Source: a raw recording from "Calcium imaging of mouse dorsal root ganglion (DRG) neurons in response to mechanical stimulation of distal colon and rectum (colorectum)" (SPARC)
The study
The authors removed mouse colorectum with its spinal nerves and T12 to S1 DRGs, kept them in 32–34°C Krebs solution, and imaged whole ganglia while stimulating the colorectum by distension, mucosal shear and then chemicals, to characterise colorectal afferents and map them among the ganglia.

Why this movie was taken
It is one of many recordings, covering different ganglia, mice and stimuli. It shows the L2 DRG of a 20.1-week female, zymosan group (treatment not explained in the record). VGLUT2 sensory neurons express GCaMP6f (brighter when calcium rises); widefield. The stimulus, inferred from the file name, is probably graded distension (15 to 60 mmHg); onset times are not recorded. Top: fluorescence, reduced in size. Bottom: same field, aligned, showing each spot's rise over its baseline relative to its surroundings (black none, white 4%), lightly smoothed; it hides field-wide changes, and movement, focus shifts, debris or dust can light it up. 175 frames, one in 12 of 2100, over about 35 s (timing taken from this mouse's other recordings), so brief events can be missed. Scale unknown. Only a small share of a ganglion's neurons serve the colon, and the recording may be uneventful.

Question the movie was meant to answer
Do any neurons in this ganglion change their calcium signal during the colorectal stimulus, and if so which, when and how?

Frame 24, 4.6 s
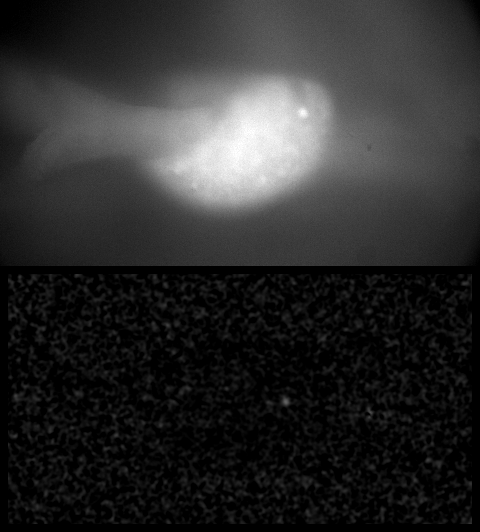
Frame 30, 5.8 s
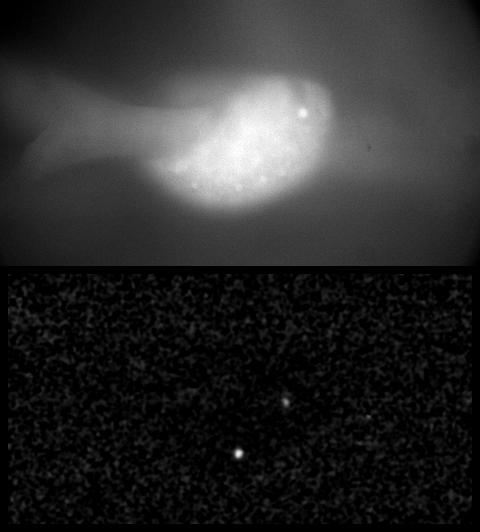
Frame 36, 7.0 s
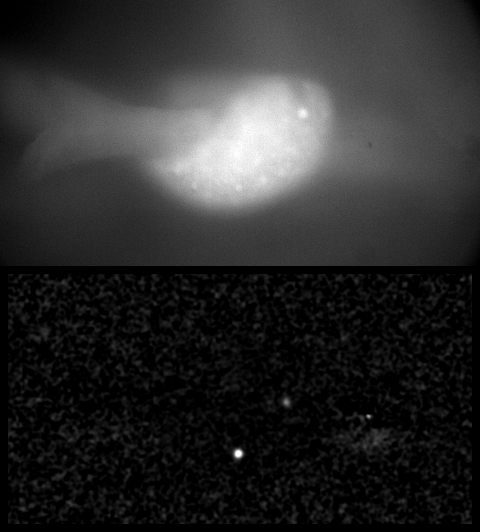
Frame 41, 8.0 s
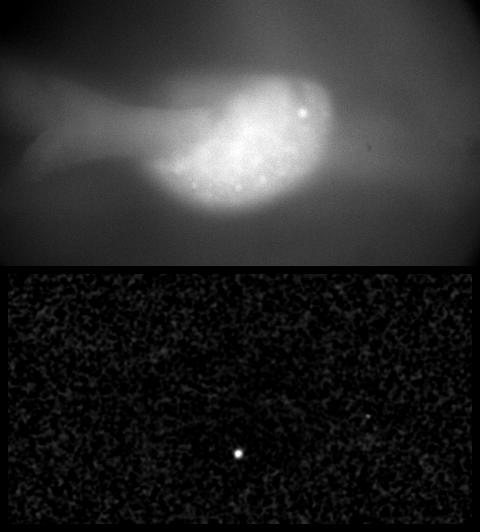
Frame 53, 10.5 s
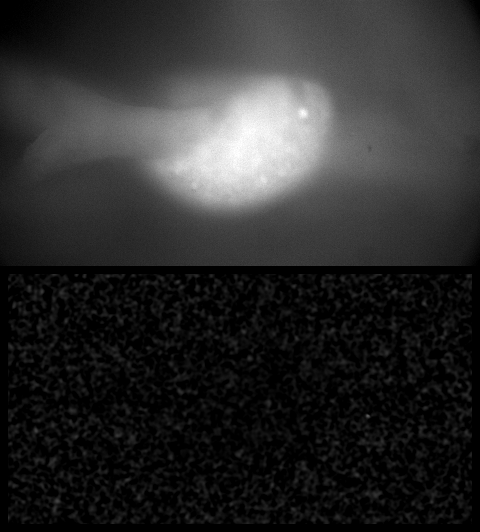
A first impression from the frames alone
One marginal neuron gives a single large, plateau-like bout and then stays silent through three later tissue shifts. Seen: the soma goes from background to about 5-6% within roughly 0.4 s, stays above the 4% display ceiling for about 2.5 s, then declines without rebounds (time constant near 1 s) and never returns. Established: a single GCaMP6f spike response peaks faster and does not hold a plateau, so a spike train or prolonged calcium entry is likely. Inference: it starts about 1.6 s before the first clear ganglion shift and ignores the later ones, so it looks more like a spontaneous burst than a graded stretch response. A pressure change that precedes visible movement, or strong desensitisation after one response, remains possible.

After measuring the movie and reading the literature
One gut-ganglion neuron fires once, cause unresolved
In this ganglion still connected to the bowel, one sensory neuron really does light up once for about four seconds, but it was active in two of four recordings of the ganglion and nothing measured here ties it to, or frees it from, the bowel stimulus.

The trigger of this bout cannot be tested here: there is no pressure log, no unstimulated recording and no nerve block. What can be tested is whether the bout is real and whether it follows tissue motion, the only proxy for the stimulus.

It is real. In the raw fluorescence one soma near the ganglion's lower edge rises 7.2% above its surroundings at frame 29, holds for about 2.5 s and decays with a 1.36 s time constant. Noise is 0.36%, and a search of the whole ganglion finds one other convincing cell. The tissue is still during the rise and the spot is compact and unsaturated. The display ceiling does not explain the plateau, which is present in the unclipped panel. Keeping one frame in 12 could hide spikes within it, but not create it.

Repeated spiking is the likely source: single-spike transients in this system average 1.31 s wide, this bout 4.2 s by the same criterion. The spike train itself is inferred.

'Single' holds for this movie only. The same position, probably the same cell, is active in 2 of 4 recordings of the ganglion: this one and one shear run. It is silent in the other distension run, at a focal plane where its blurred signal should have shown.

'Spontaneous' is possible, not shown. Against it, a second neuron overlaps the bout and stops within 3.5 frames of it, and the bout begins just before the tissue first moves at frame 33; each would happen by chance about 5% of the time, and both were noticed after the fact. For it, only 1 of 7 cell-bouts in this ganglion's recordings begins near motion onset, which chance easily gives (p = 0.53); the second neuron starts 11 and 26 frames before motion in its two bouts; and the cell's signal does not follow displacement in either recording. It also ignores the later shifts. These results moved me from an evoked bout to ongoing activity, intrinsic or contraction-driven (about 50%), with an evoked response at about 35%. The listed Krebs has no nifedipine, so contractions are plausible, but no movie shows the bowel.

A similar early bout appears in 1 of 2 other ganglia viewed.

The source paper describes fused distension responses and four classes; what I read does not mention one-bout cells, and its neurons came from males. Spontaneous ganglion activity is already documented with lidocaine controls in PMC11017743, including some in control animals. What remains is one well-resolved example with an unknown trigger. Aligning the full-rate trace to a pressure log would decide it.

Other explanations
1. Evoked by the applied stimulus, e.g. the first distension step, pressure reaching the endings before the ganglion is dragged (about 35%). For: overlap with N1; onset just before motion (each about 5% by chance, post hoc); 4.2 s width near the 5-s steps; motion starts at frames 27-43 in this and 4 other movies, which could mark a programmed event (the sixth movie was too unsteady to score). Against: 1 of 2 distension runs; no response to later steps; 1 of 7 bouts near motion onset; N1 starts at frame 10 in one run and 21.7 in the other, so not clock-locked. Motion is only a proxy for pressure.
2. Strong desensitisation after one step: a sub-case of rival 1. Recovery is shown if both bouts are the same cell, but run order is unknown.
3. Single-spike transient (under 5%): paper's mean is 1.31 s at 25% of peak, M is 4.2 s.
4. Motion, focus, debris or light artefact (about 3%): no shift during the rise, round compact spot, far above other sites. A field-wide dip near frame 36 comes after onset and is shared with background.
5. Remaining probability (about 7%): other causes such as cut-axon or light-related discharge; not testable.
Separately, a different cell at another depth may have produced the Lyr1-shear bout (about 15%); then M was active in 1 of 4.

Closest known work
Nearest for the preparation: PMC7991386 (opened). Same rig, tissue, indicator and fused multi-spike responses. Differs: assigns cells to classes by programmed stimuli; unrepeated bouts not described in what I read.
PMC6513768 (opened, passages): 791 colorectal neurons, same stimuli and classes; transients return to baseline in 1-2 s and sum at higher rates. Differs: lumbosacral ganglia, nifedipine present.
Nearest for the reading: PMC11017743 (opened, passages): spontaneous DRG calcium activity in vivo, blocked by lidocaine; 7.9% of cells active even in saline controls. Differs: GCaMP6s, somatic L4 DRG, minutes-long records, controlled origin.
PMC6529466 (abstract only): spontaneous L4 DRG activity after L5 nerve transection; rat, injury.
Left as new: only one example of such a bout in a thoracolumbar ganglion of a colorectum preparation, without a known trigger.

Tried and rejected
- First draft's evoked-bout preference (55%): withdrawn after a check (1 of 7 bouts near motion onset, p = 0.53; no correlation with displacement).
- Lyr1 and Lyr2 as simultaneous planes of one run: rejected; detrended motion and brightness are barely correlated at zero lag (r 0.09 and 0.23 distension; 0.07 and -0.06 shear), and cell time courses differ. Treated as separate runs.
- Step times from motion: steps near 68, 87-90 and 153-154 recur in the 2 distension runs, which would put M in a baseline period; but quiet-to-motion onset at 27-43 occurs in distension and shear runs alike. No start time is claimed.
- Brightness dip as stimulus marker: timing varies between runs and it is field-wide; not used.
- Bright cell in Lyr2 shear (x 222, y 172) as M: rejected, a different position.

